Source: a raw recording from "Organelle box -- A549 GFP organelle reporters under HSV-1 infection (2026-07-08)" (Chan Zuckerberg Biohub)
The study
Live A549 human lung adenocarcinoma cells, each well carrying one GFP-tagged organelle marker, are left uninfected or infected with mCherry-tagged herpes simplex virus 1 (HSV-1) at MOI 3 and imaged on a spinning-disk confocal every 3 h.

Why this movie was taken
It is one infected field in a collection comparing organelle markers with and without virus. For this marker there are 21 infected fields (wells B5, C5) and 14 uninfected fields (wells A5, D5). Nobody chose it for what it shows. Top left: GFP-tagged ATP1B3, a plasma membrane marker, as a maximum projection that may not span the cells' whole depth. Top right: label-free phase reconstructed from brightfield. Bottom left: the virus's mCherry, which fills infected cells. Bottom right: Hoechst (DNA). The last three are single planes. Seven frames, at 0, 3, 6, 9, 12, 15 and 18 h after virus was added; 0.351 µm per pixel. Fluorescence has gamma 0.7 and fixed contrast; the brightest parts can saturate. Bleaching, drift and focus are uncorrected. Cells can move, divide or detach unseen between frames, and fields of one well may overlap.

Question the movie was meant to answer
What, if anything, changes in the plasma membrane marker, cell shape, viral mCherry and nuclei over 18 h after virus addition, and when?

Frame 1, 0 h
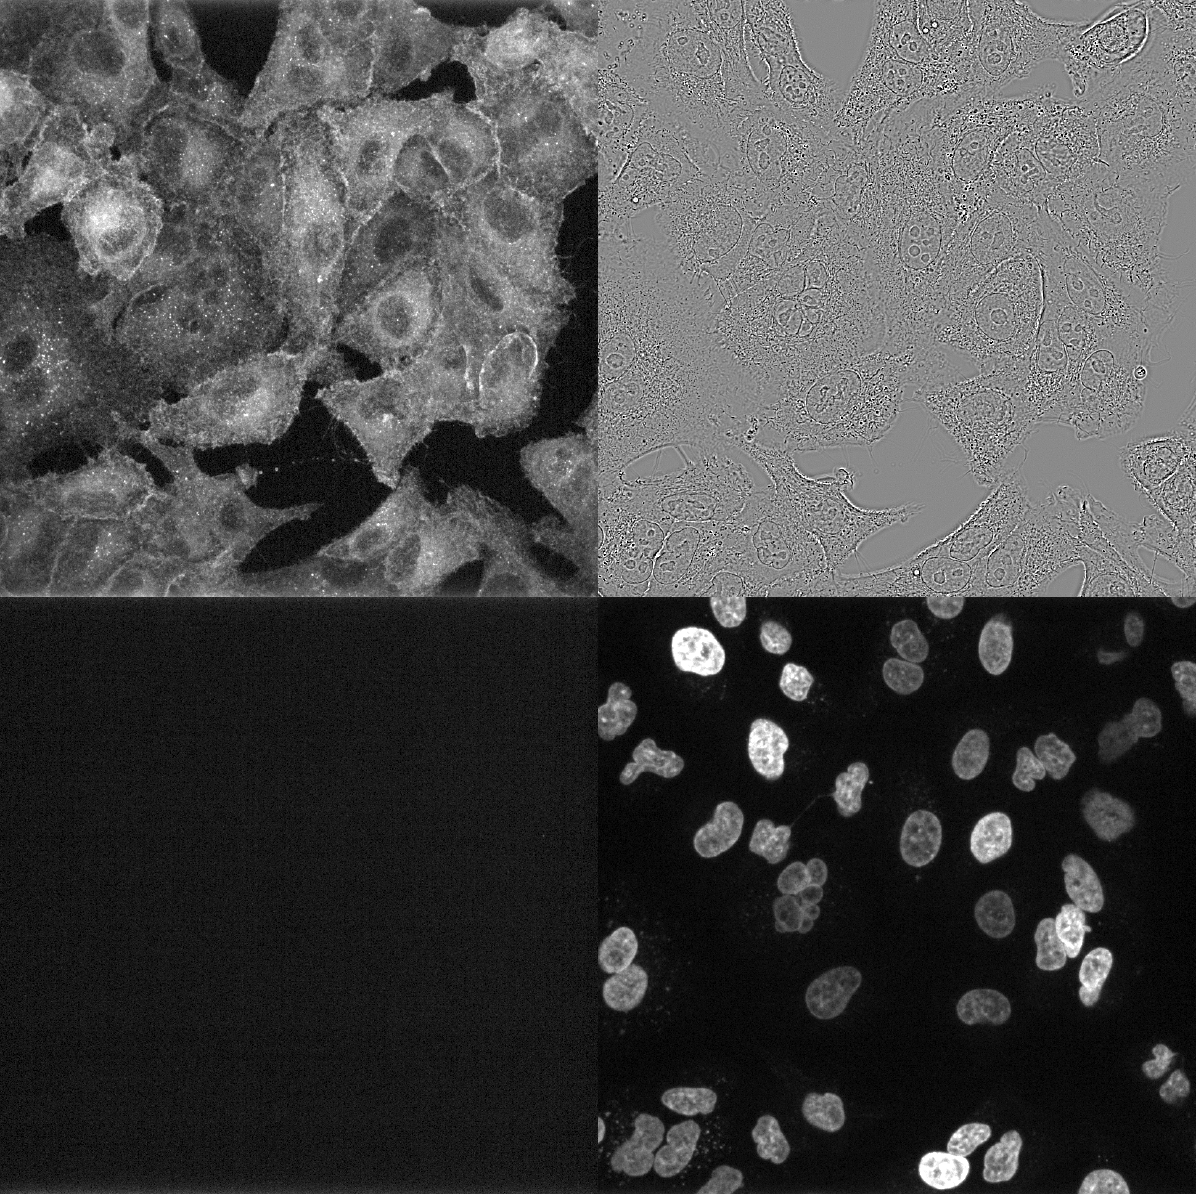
These A549 lung carcinoma cells carry GFP on ATP1B3, the β3 subunit of the Na⁺/K⁺-ATPase. In other work, β subunits help the catalytic α subunit fold, leave the ER and reach the plasma membrane, where the pump maintains the Na⁺ and K⁺ gradients that set cell volume and membrane potential. HSV-1 will test this system: its capsids deliver DNA into the nucleus, viral genes are expressed in a cascade, and viral glycoproteins later use the same secretory route to the surface.

At 0 h the cells look uninfected. They are flat and well spread in a patchy sheet with open gaps. ATP1B3 marks cell borders and fine edge protrusions, with a broad haze expected from upper and lower membranes projected together. Scattered puncta are probably endosomes or transport vesicles, and brighter perinuclear signal in some cells is probably ER–Golgi pools. Expression varies from cell to cell.

Viral mCherry is at background, as expected before viral gene expression. Most nuclei are smooth ovals with textured chromatin, and phase shows nucleoli. However, several are lobed, one cell has a cluster of nuclear lobes or micronuclei, and a thin DNA thread joins two nuclei, probably a chromatin bridge. These irregularities predate any viral effect, so they cannot later be credited to infection.

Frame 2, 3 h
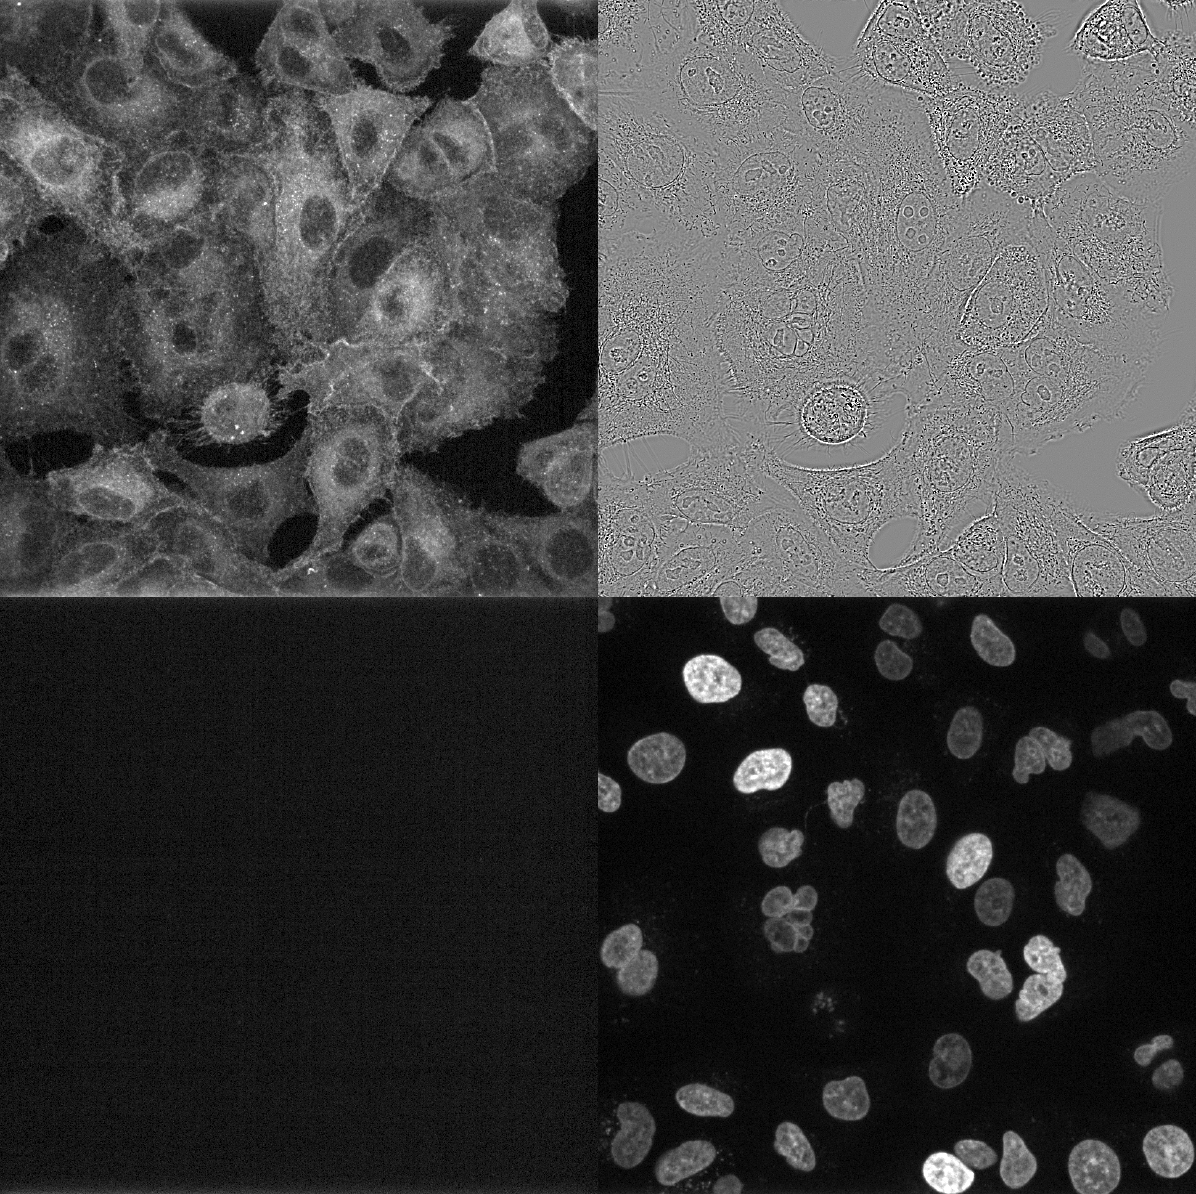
The cells are still behaving like a motile, growing epithelial sheet, and nothing visible yet can be assigned to the virus. Viral mCherry remains at background. That doesn't rule out entry or early viral gene expression, since fluorescent protein must accumulate and mature before it shows.

Cells have migrated and spread into the central gap, narrowing it, while ATP1B3 still marks ruffled edges, fine protrusions and scattered puncta. Its typical level over cells is about a fifth lower, against 4–7% in three uninfected fields; other infected fields vary, so this is only a weak early hint. A few upper-edge cells have narrowed and grown beaded margins.

The cell bordering that gap has rounded up. ATP1B3-coated retraction fibres radiate from it to where it was spread, and its oval nucleus is replaced by faint DNA specks in this plane. This is probably mitotic rounding: the cell stiffens its cortex and loosens its adhesions, lifting condensed chromosomes largely above the Hoechst plane. Early death or virus-induced rounding is possible, but an isolated mCherry-negative cell at 3 h gives little support for the latter.

The multilobed nucleus and chromatin bridge persist, the bridge now slack and curved, which fits pre-existing division errors.

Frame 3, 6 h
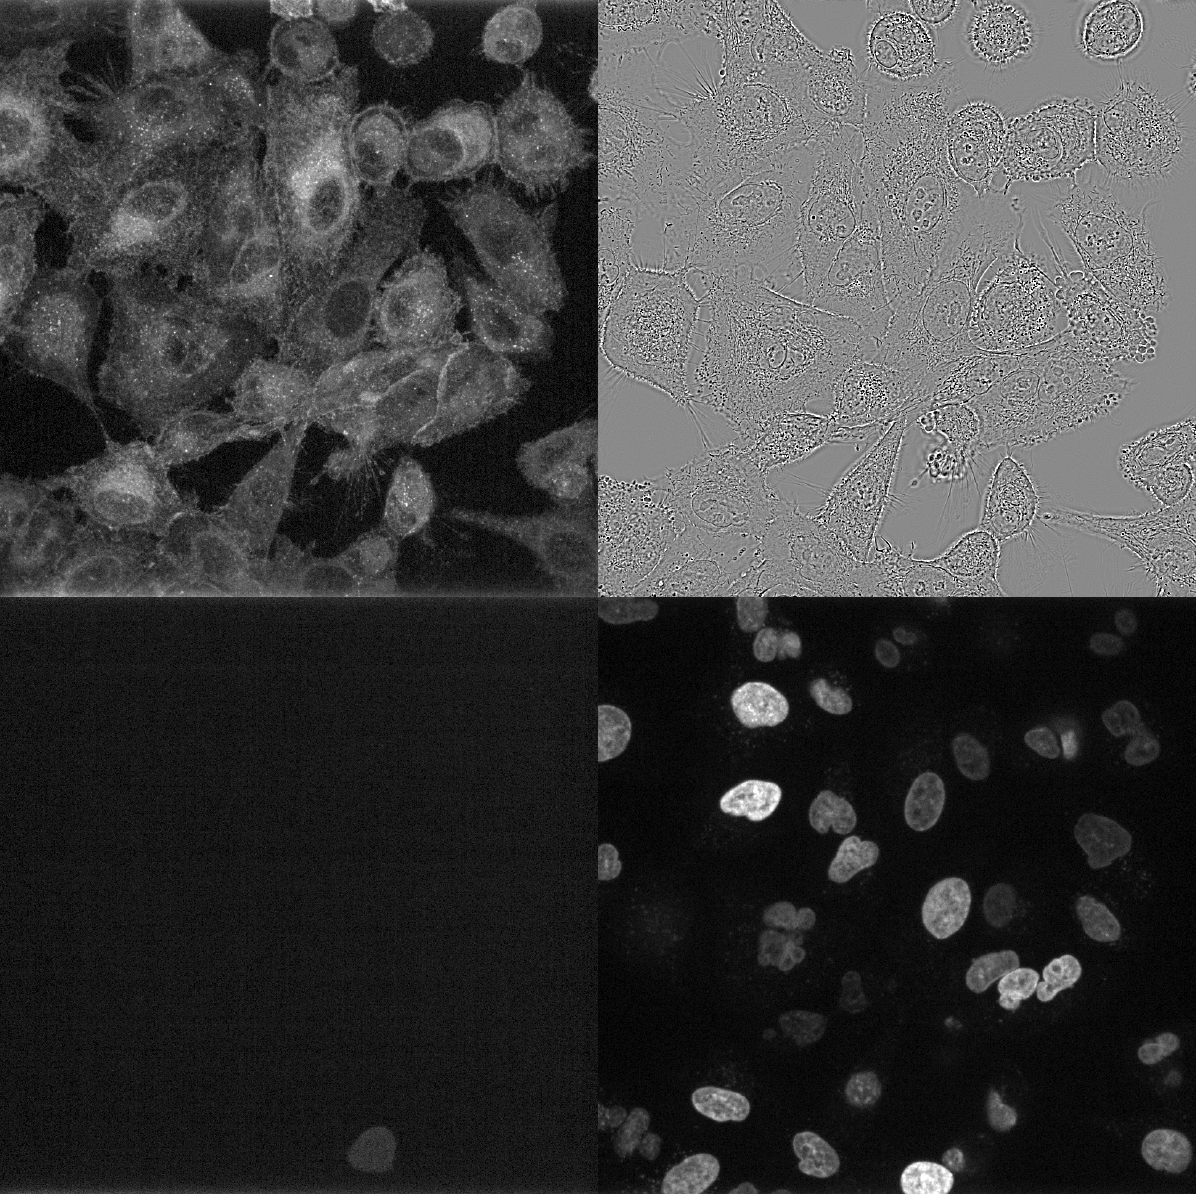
Parts of the sheet are now contracting and pulling apart, and the first cell has made detectable viral mCherry. One compact cell at the lower edge is dimly and evenly filled, showing that viral gene expression has produced enough mature reporter to see.

Many mCherry-negative cells have also pulled in. Along the upper edge, spread neighbours are now rounded, gaps have widened, and fine fibres extend over vacated ground. Cells now cover about 79% of the field, down from 91% at 3 h, whereas three uninfected fields kept closing their gaps. That favours an early effect of infection, with cytoskeleton and adhesions loosening before the reporter is visible, over general imaging stress. A blebbing cell beside the gap may be dying.

ATP1B3 still marks rims and puncta, but its typical level over cells is now nearly 40% below 0 h, compared with 13–17% in uninfected fields. Surface pump may be falling, although thickness and focus also change as cells round.

Two small cells with faint nuclei now sit where the 3 h rounded cell was, supporting mitosis. The multilobed nucleus persists, but the chromatin bridge is no longer visible. Most other nuclei keep textured chromatin, and faint ones may have lifted out of plane.

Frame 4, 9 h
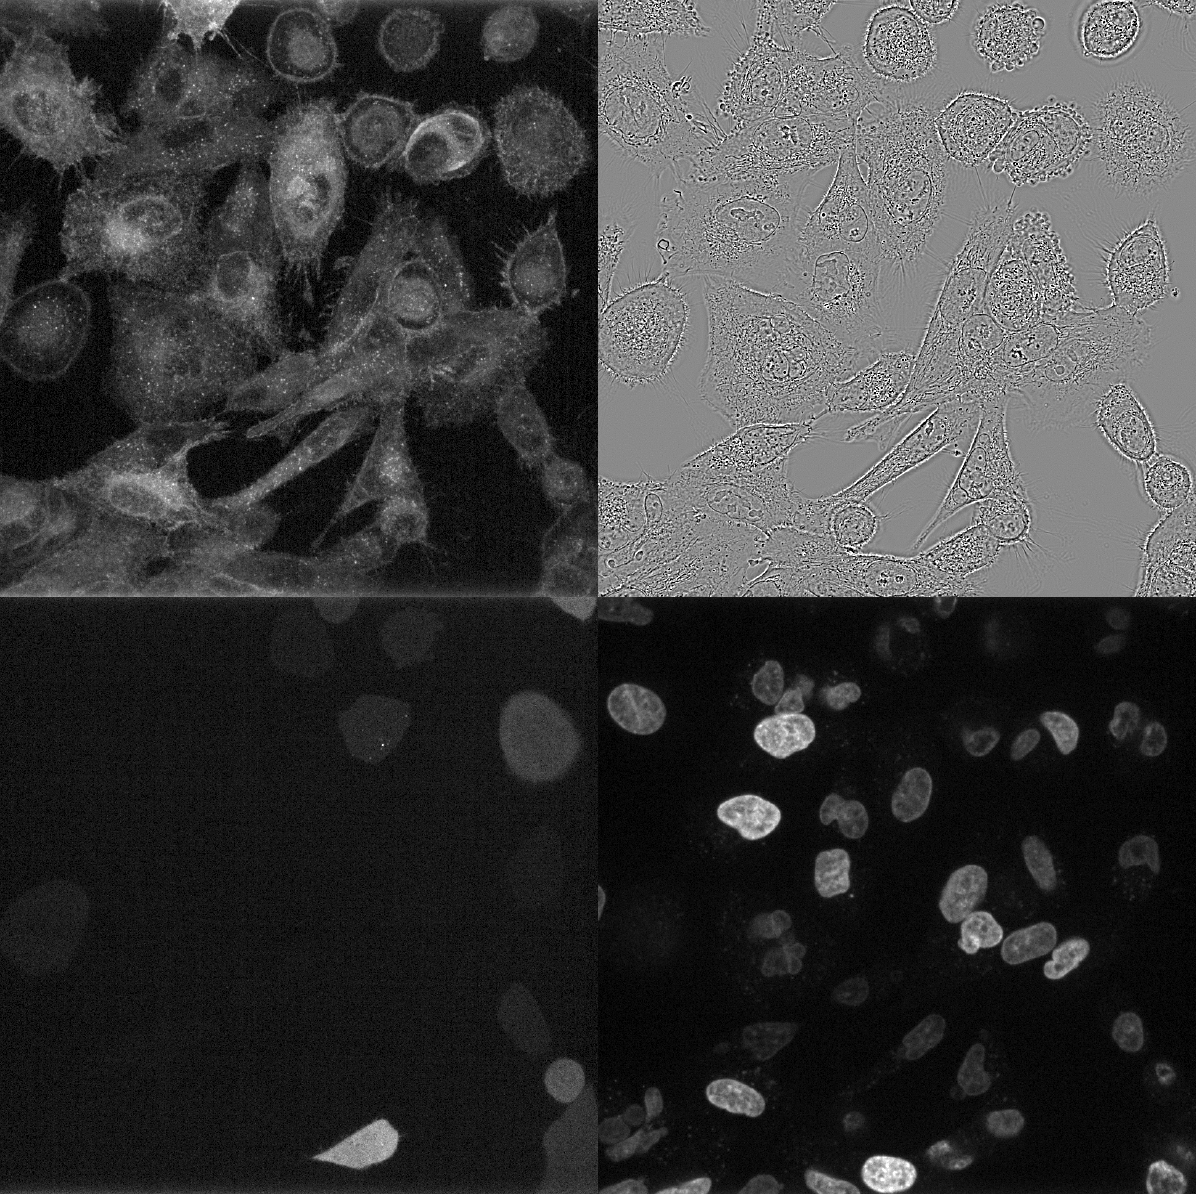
Viral gene expression has spread to a distinct set of cells, and these are mostly the ones that have rounded. The lower-edge cell has brightened strongly, and about ten more show mCherry at varied levels, probably reflecting different viral dose and start time; in other HSV-1 work, onset between cells can differ by more than 3 h [PMC5671993]. Several upper-edge cells that were rounded but mCherry-negative at 6 h are now positive, which strengthens the case for early cytopathic rounding. A few rounded cells still lack detectable mCherry. One positive upper-edge cell already carries a few mCherry puncta.

Several positive cells, including the punctate one, now have Hoechst-poor nuclear interiors with DNA toward the rim. This probably reflects viral replication compartments displacing host chromatin, although a single plane through a rounded nucleus could exaggerate it. The larger dark centre in the upper-edge binucleate cell is different: it is ATP1B3-rich cytoplasm between nuclei pushed aside.

Most mCherry-negative nuclei remain textured, and spread cells are still extending processes across the lower gap. ATP1B3 persists on the rims of rounded cells, but its typical level over cells is now about half that at 0 h. Central haze in some rounded cells could be internal pools or simply greater cell thickness.

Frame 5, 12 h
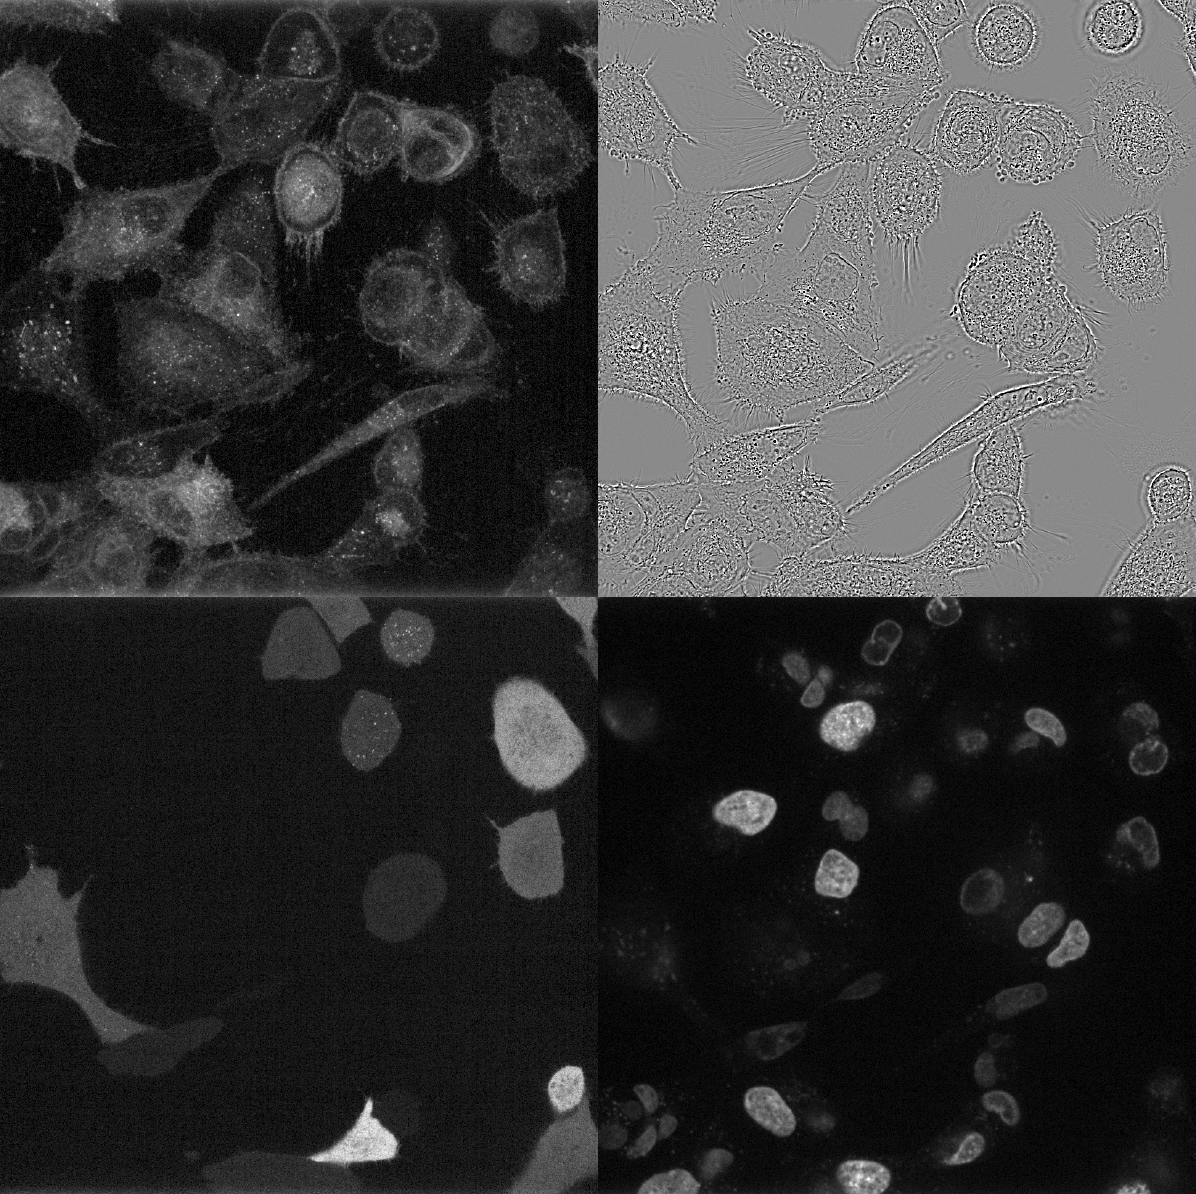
Infection is deepening in cells that were already positive and reaching detectable expression in others, with nuclear remodelling following. The large cell and its neighbour at the right edge have brightened markedly, and a central cell is now dimly positive. Its nucleus, like several at the upper edge, has become a hollow Hoechst ring. That strengthens the 9 h reading of growing replication compartments pushing chromatin to the rim [as in PMC6832731], since textured nuclei persist in mCherry-negative cells.

Two upper-edge cells carry clearer mCherry puncta, possibly viral assemblies or reporter in degradative compartments.

The spread central group has contracted into a compact cluster, and an mCherry-negative cell above has shrunk, leaving ATP1B3-lined retraction fibres. Early infection, mitosis or tension from neighbours could explain the latter. Rounding is not a reliable one-way marker: the dimly positive round cell at the left edge has re-spread, becoming brighter and angular with a long process.

ATP1B3 is now being redistributed. Coarse internal puncta stand out in that re-spread cell and in rounded positive cells, while rims remain visible. Its typical level over cells is about 60% below 0 h, a fall not matched in uninfected fields, so trapping of pump inside and loss of total protein are both possible.

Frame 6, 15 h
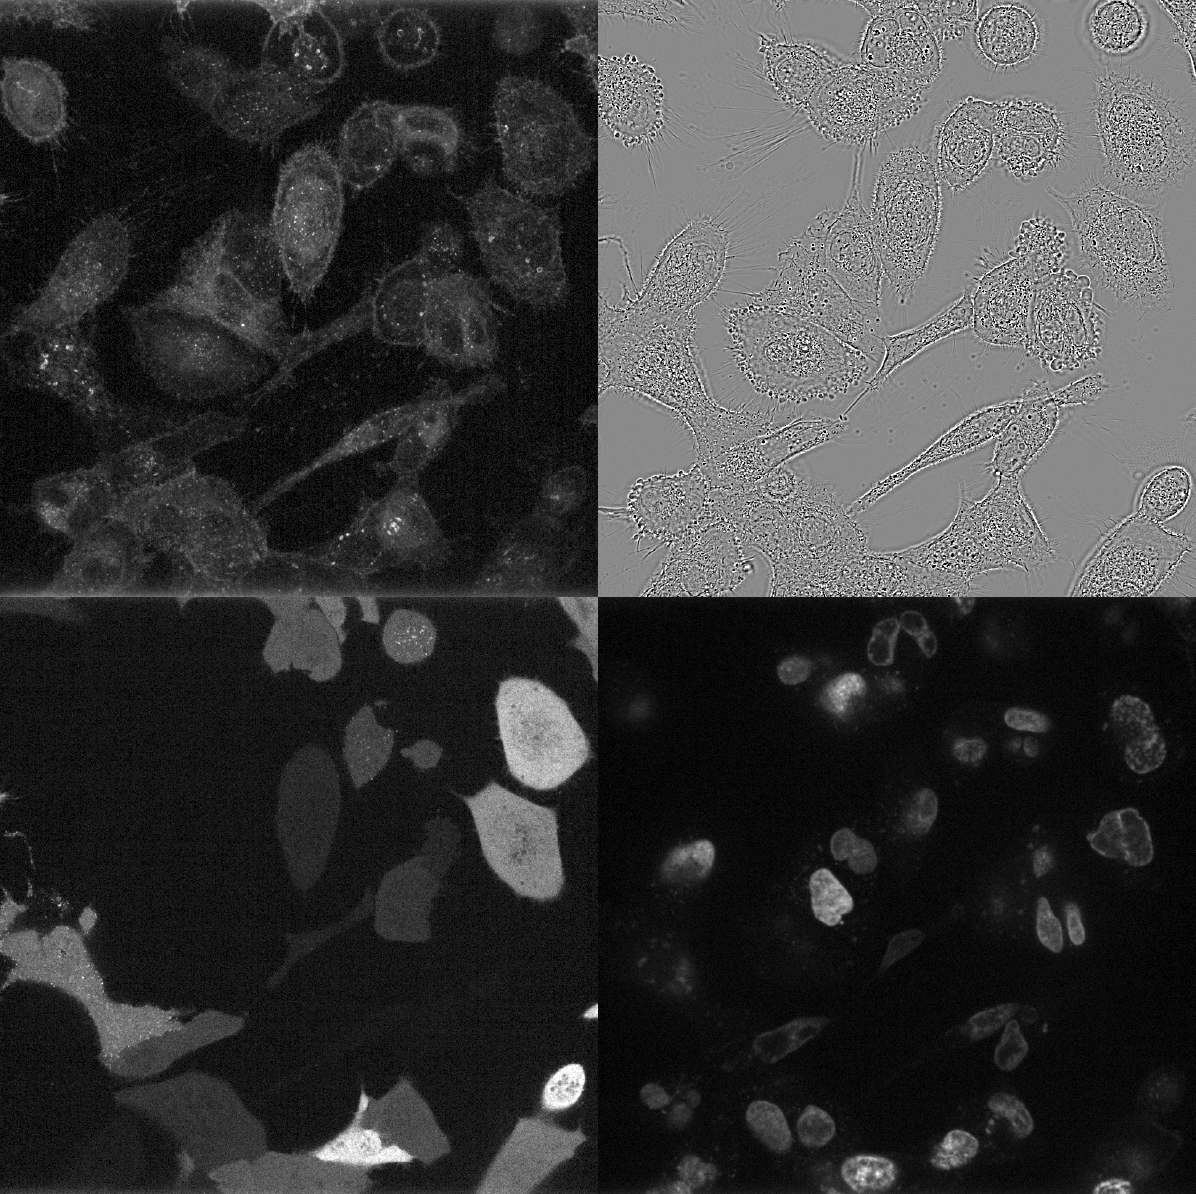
Infection is still advancing on several cellular clocks. The lower of the two large right-edge cells has brightened strongly in viral mCherry and re-spread, its footprint growing from about 600 to nearly 1,000 µm². Its nucleus is now broad, with DNA along the rim and in thin strands, consistent with enlarging replication compartments. More cells at the lower edge have become detectably positive.

The shrunken cell with retraction fibres at 12 h is now dimly mCherry-positive and elongated, with one visible nucleus. That favours infection-linked contraction before detectable reporter over mitosis, though it doesn't prove the cause.

Below the centre, a cell with mCherry still at background has a teardrop nucleus whose DNA has moved to the rim. Textured nuclei persist in other negative cells, so nuclear remodelling can apparently precede visible reporter.

The mCherry-excluding holes in the small, bright right-edge cell, faint at 12 h, are now distinct, probably vacuoles or swollen organelles. Several cells have beaded, blebbing margins, including mCherry-negative ones, and a negative cell at the upper left has rounded. These changes could be early infection or general stress.

ATP1B3 still marks rims, with prominent internal puncta in several cells, perhaps endocytic or secretory compartments, but its typical level is now about a third of that at 0 h and equally low over positive and negative cells.

